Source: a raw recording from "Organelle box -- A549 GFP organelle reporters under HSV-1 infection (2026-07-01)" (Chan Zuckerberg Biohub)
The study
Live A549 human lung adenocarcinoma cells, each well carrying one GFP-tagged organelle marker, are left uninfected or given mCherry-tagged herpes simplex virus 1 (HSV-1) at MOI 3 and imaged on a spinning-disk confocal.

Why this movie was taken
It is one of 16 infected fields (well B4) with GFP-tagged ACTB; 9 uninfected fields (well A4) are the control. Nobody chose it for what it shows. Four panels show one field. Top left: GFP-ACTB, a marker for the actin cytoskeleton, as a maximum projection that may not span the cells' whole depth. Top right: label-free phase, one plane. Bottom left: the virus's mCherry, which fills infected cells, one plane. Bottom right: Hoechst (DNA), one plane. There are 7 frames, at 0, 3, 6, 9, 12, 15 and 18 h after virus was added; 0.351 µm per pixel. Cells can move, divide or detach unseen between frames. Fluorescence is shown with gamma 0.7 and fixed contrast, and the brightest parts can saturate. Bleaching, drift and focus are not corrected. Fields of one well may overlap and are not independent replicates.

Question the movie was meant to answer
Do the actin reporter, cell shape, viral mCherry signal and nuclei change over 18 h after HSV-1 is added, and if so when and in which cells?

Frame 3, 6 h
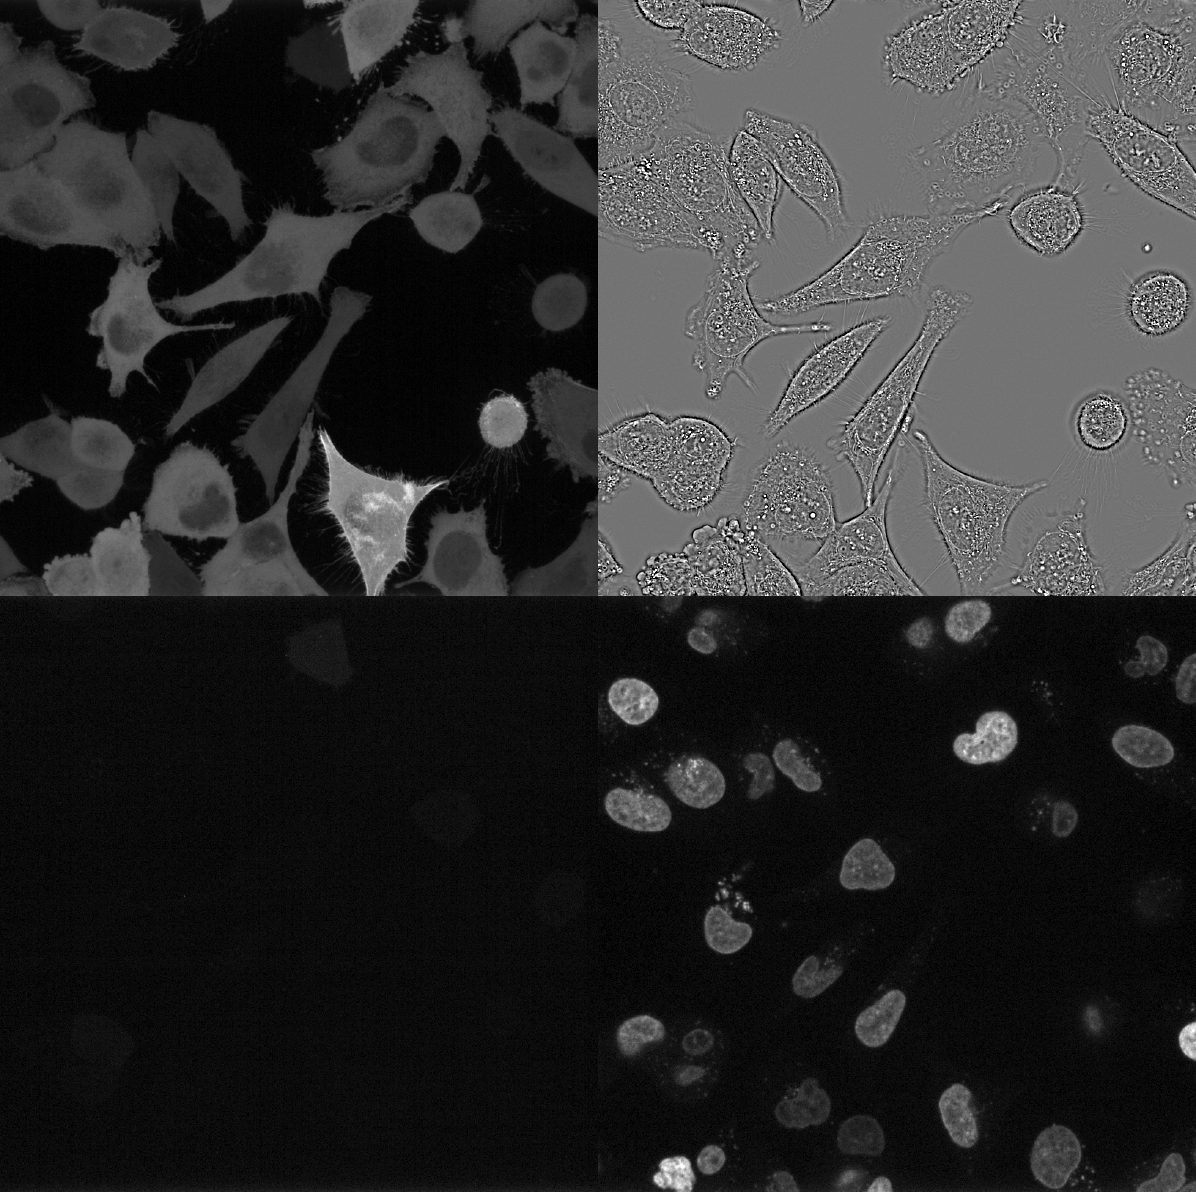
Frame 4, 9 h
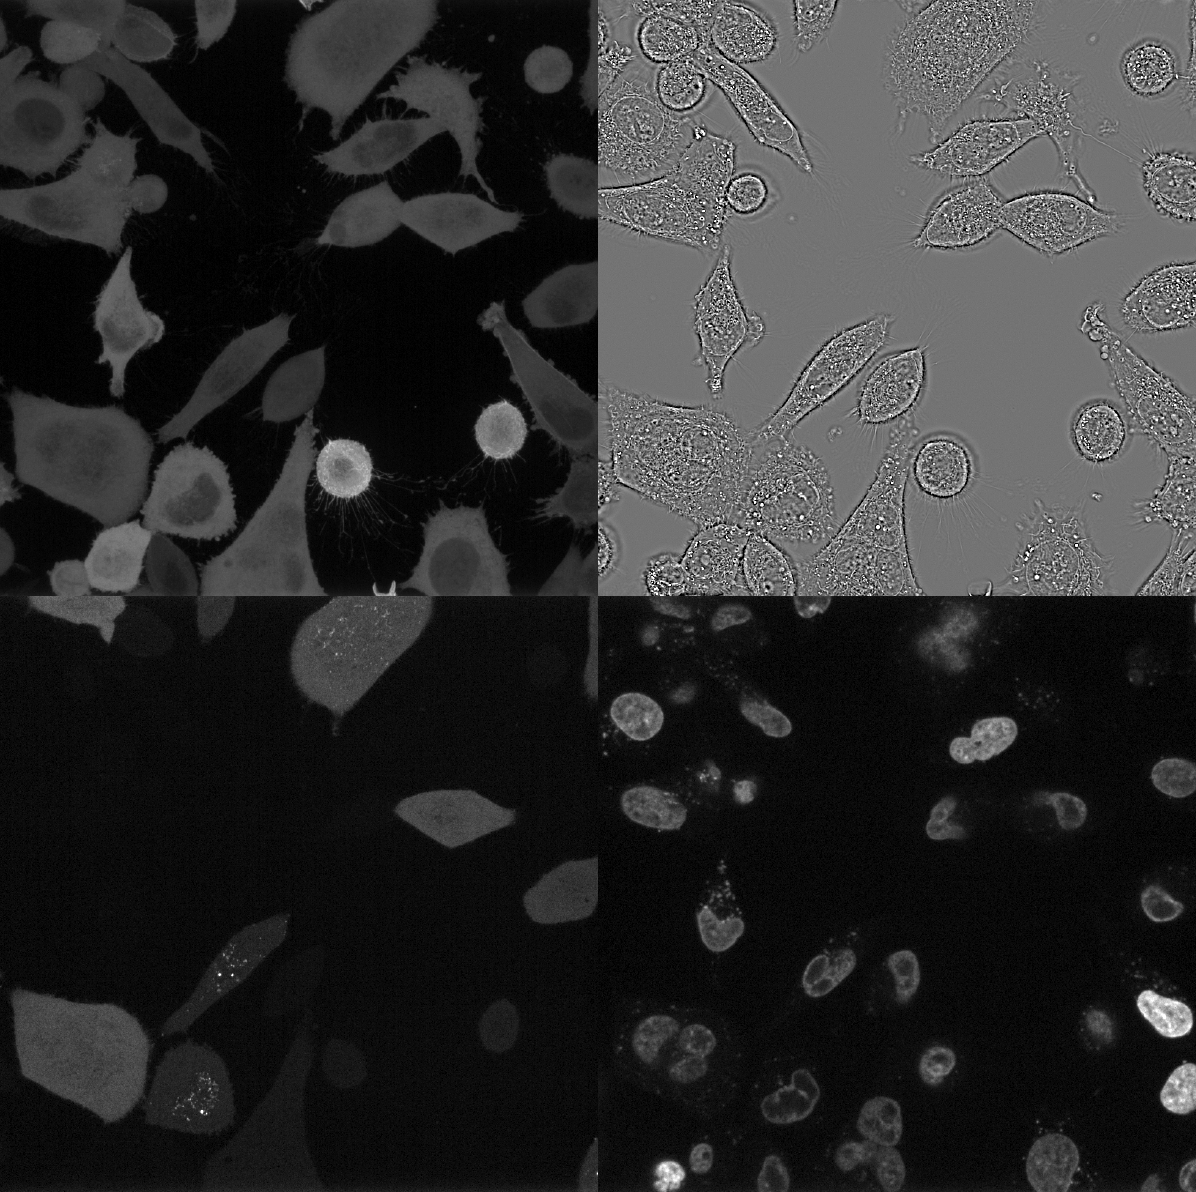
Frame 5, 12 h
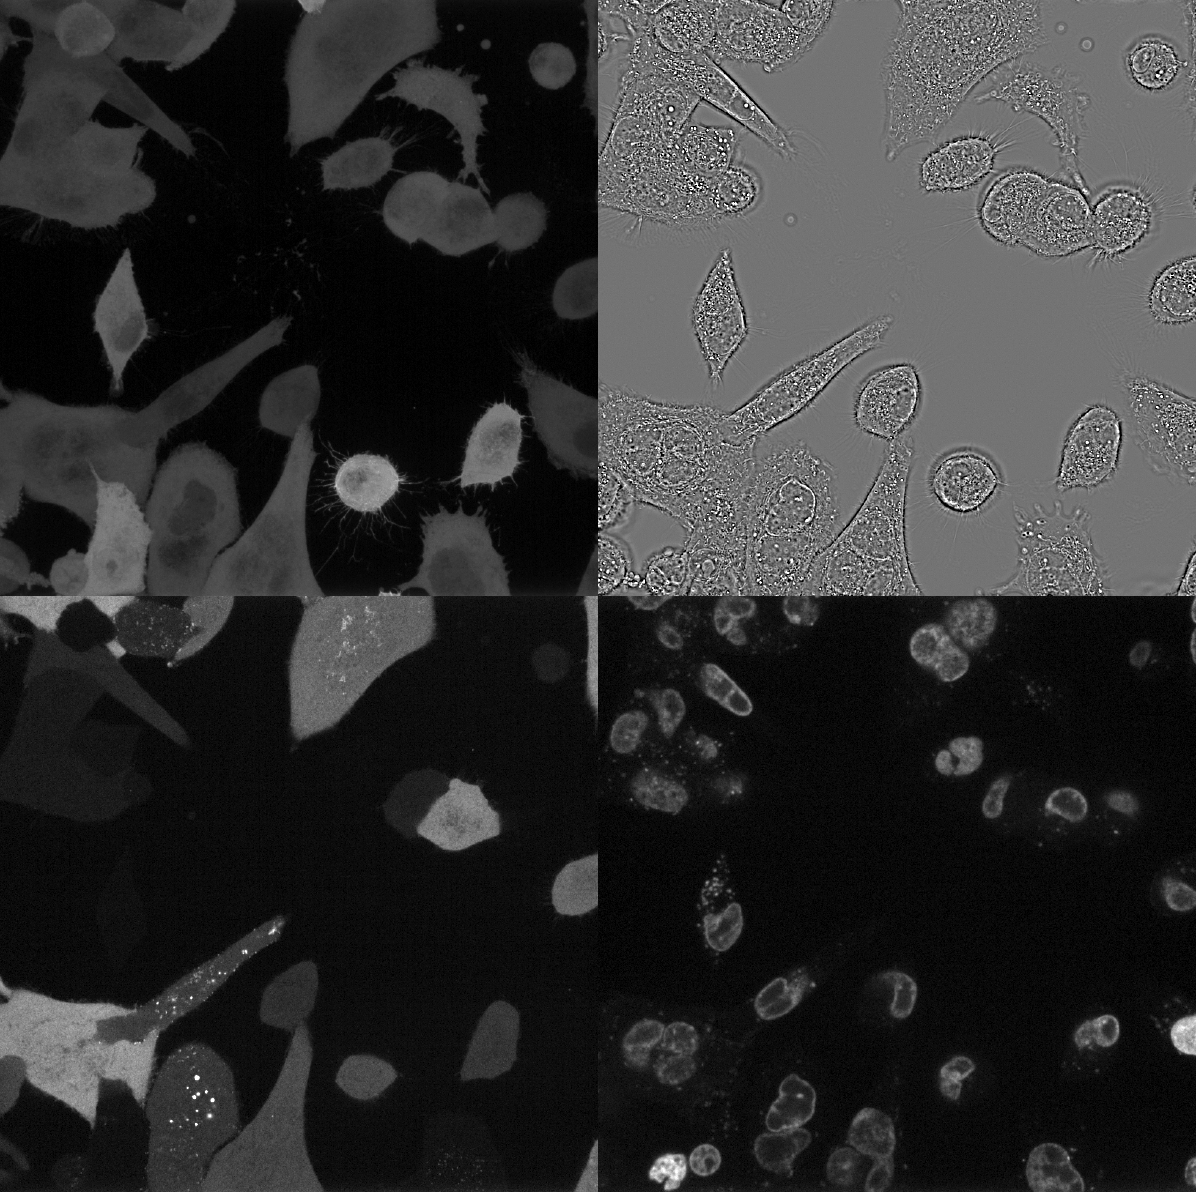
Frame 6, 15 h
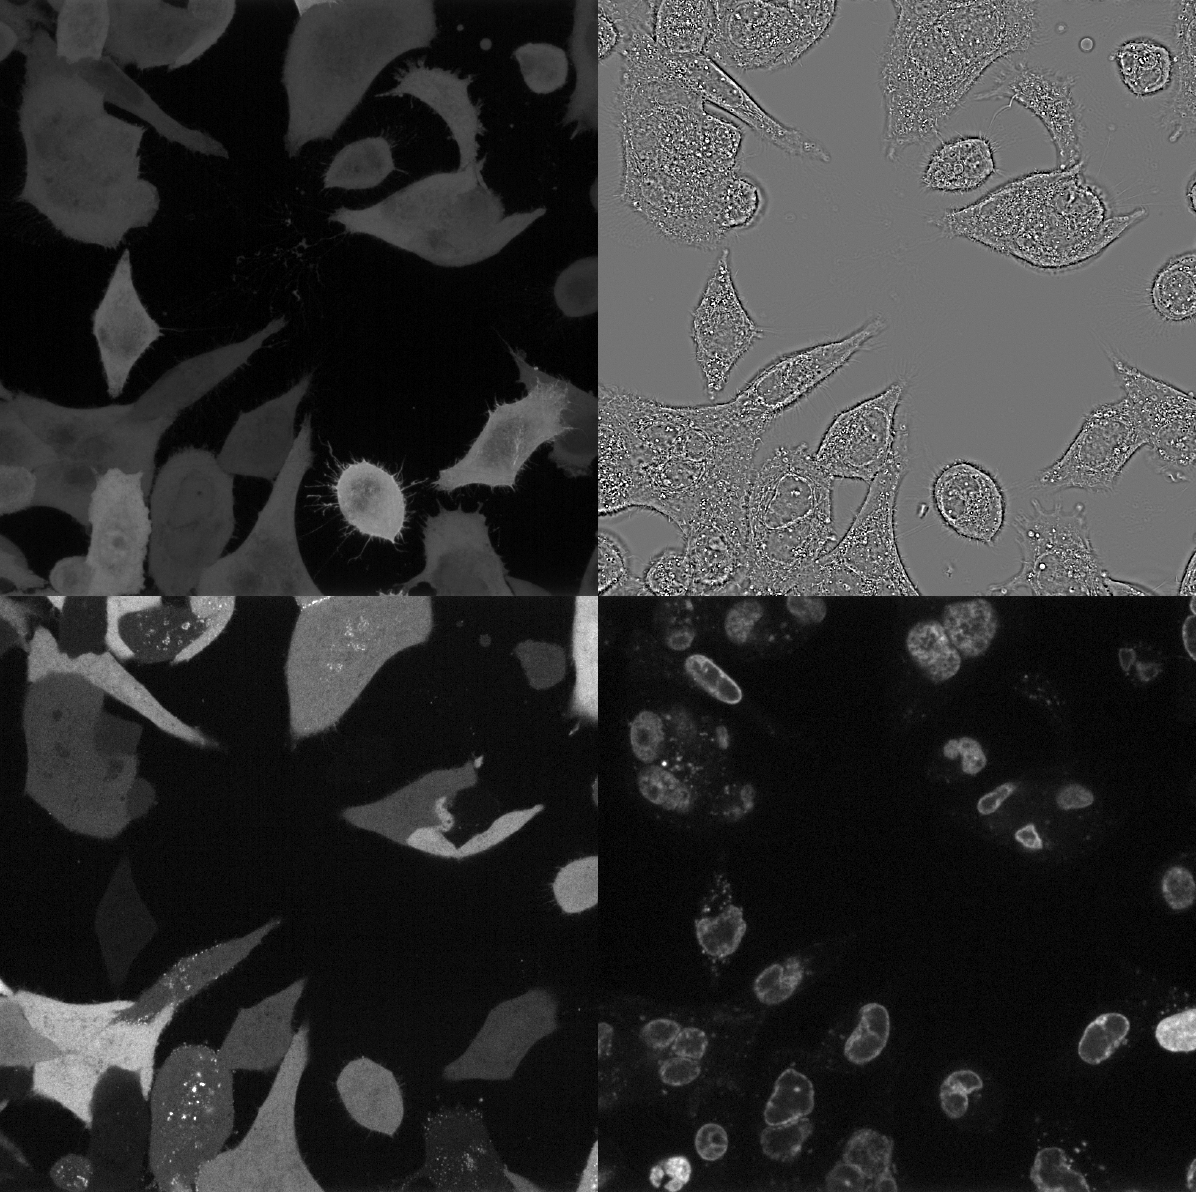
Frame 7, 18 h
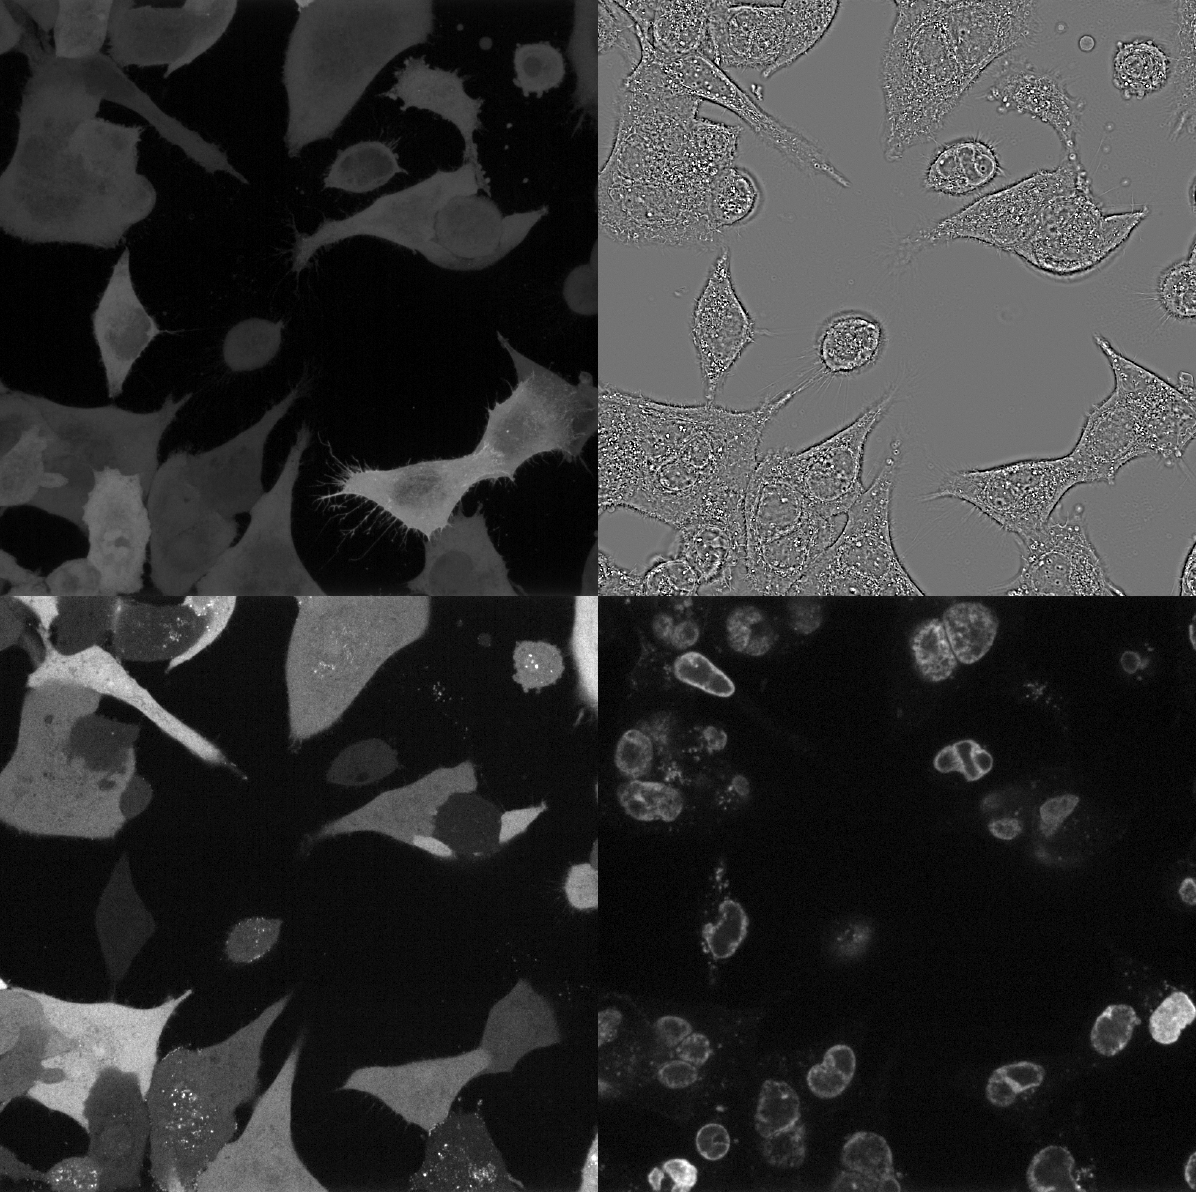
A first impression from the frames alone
Rounded infected cells respread, apparently back along their retraction fibres, and meet again. The two cells are joined by a thin bridge at 0–3 h, become balls with radiating fibres by 9 h, and thin fibres lie in the space between them. From 12 to 18 h both spread and their bodies come into contact across that space while mCherry rises and their nuclei hollow. Retained fibres may keep adhesion sites and steer respreading, as fibres do for cells after mitosis. Rounding in HSV-1 infection is usually described as a progressive cytopathic change, so orderly recovery late in infection deserves attention. Only two cells show it fully.

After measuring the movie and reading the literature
Some rounded HSV-1-infected cells flatten out again
In one well of herpes-infected lung cells, 8 of 18 isolated round cells that were followed flattened out again while carrying viral signal, including two neighbours that ended up touching; whether the thin fibres tethering them steer this return is not settled.

What could not be tested comes first: all infected fields are from one well, frames are 3 h apart, and there is no adhesion marker, fibre cutting or mock-handled well. Cause and mechanism are inferred.

What is seen: two neighbouring cells, far brighter in actin-GFP than the others, can be followed through all seven frames. The right becomes a ball by 6 h, the left by 9 h, so not together. Both stay tethered by thin branched fibres that hold their positions for hours. The right goes from about 848 to 232 µm2, back to 804 at 15 h, then 686. The left falls to 318 and reaches 793 by 18 h. They meet at 18 h without fusing. mCherry rises and nuclei become hollow.

The wider count: of 18 isolated balls picked by shape in four infected fields, 8 respread, 8 did not, 2 were unclear, by eye. The 8 come from three fields; the fourth has one large cell that contracts and re-expands. All 8 carry mCherry at 18 h, at levels overlapping those of cells that stayed round. Covered area falls in 4 of 4 infected fields and rises in 2 of 2 controls.

Could the imaging produce it? GFP is a maximum projection that may miss part of a cell's depth, so areas are outlines, not contact areas. But the single-plane mCherry outlines expand as well in both cells, so projection alone does not explain it. Nothing is averaged over time. Gamma and fixed contrast affect thresholds: GFP dims, so lower thresholds were used at late frames, which raises late areas somewhat; the change is about 2.5- to 3.5-fold and plain by eye.

Mitosis makes similar balls in the control but fits poorly: one nucleus throughout, no division. The right nucleus is out of focus at 6 h, so an aborted mitosis stays open.

Fibre steering is weak. Only 1 of 9 cells passes its rotation test; two are negative, and the left cell named in the claim is at p 0.33. Fibre enrichment exceeds 1 in 7 of 9. Dropping two faulty masks afterwards gives pooled p 0.03, which is post hoc. Neither cell convincingly reoccupies its old footprint. Spreading into free space or towards neighbours does as well.

The record reports none of this. Nearest opened paper: PMC6249643, which cites early rounding and late flattening in vaccinia infection. HSV-1 passages I read describe rounding without recovery. What is left as new is reversible rounding in individual HSV-1-infected cells, in one well.

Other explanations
1. Spreading into free space or toward neighbours, fibres incidental (about 60% for direction): the right cell also spreads up-right where few fibres lie; most southwest fibres of the left cell are never covered.
2. Handling, medium, dye or light stress in the infected well, with recovery (about 12%): one infected and one control well only. mCherry rise and cell-to-cell timing favour infection but do not exclude it.
3. Mitotic rounding (about 7% for these two): explains fibres and respreading and occurs in the control. Against: one nucleus before and after, round in two frames 3 h apart, hollow nuclei, mCherry rising. An aborted mitosis in the right cell is not excluded (nucleus out of focus at 6 h).
4. Different cells replacing the balls (under 3%): against, unique GFP brightness and traceable nuclei. For the other six respreaders identity rests on position at 3 h intervals only.
5. Focus or projection artefact (under 5%): see full report.

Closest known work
Nearest: PMC6249643 (opened at matched passages). It cites 'cell rounding early and cell flattening late in infection' for vaccinia (Schramm 2006, not opened) and measures shrink-and-recover volume phases in vaccinia-infected cells. Same kind of event, different virus. Left as new: the same sequence in individual HSV-1-infected A549 cells, with persisting fibres.
PMC7614879 (opened at matched passages): daughter cells respread along retraction fibres into the mother's footprint; same proposed guidance, but mitotic and uninfected.
PMC5215335 (opened at matched passages): HSV-1 pUL7-pUL51 at focal adhesions maintains attachment; mutants round faster. Possible mechanism, untested here.
PMC7948757 (opened at matched passages): HSV-1 cells start to round at stage 3 and are rounded, blebbing, with thin protrusions at stage 4; no recovery in those passages.
PMC10317221 (opened at matched passages): rounding as classical HSV-1 cytopathic effect; no recovery in those passages.
PMC10165398 (abstract opening only): interphase rounding after partial adhesion loss forms retraction fibres. PMC5850386 queried, no match.

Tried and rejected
A first direction test was discarded: final masks broke as GFP dimmed and the filter picked up neighbours' edges. It gave mixed results too (ranks 1 to 10 of 24). Redone in a check with neighbour exclusion. The footprint test gave no convincing match. The control ball detector found nothing, including balls visible by eye, so it is uninformative. mCherry at 18 h did not clearly separate respreaders from non-respreaders. Rejected: both cells rounding in step; fusion at 18 h. Searches for HSV rounding with recovery found no direct report, but cover only titles and abstracts of open papers.

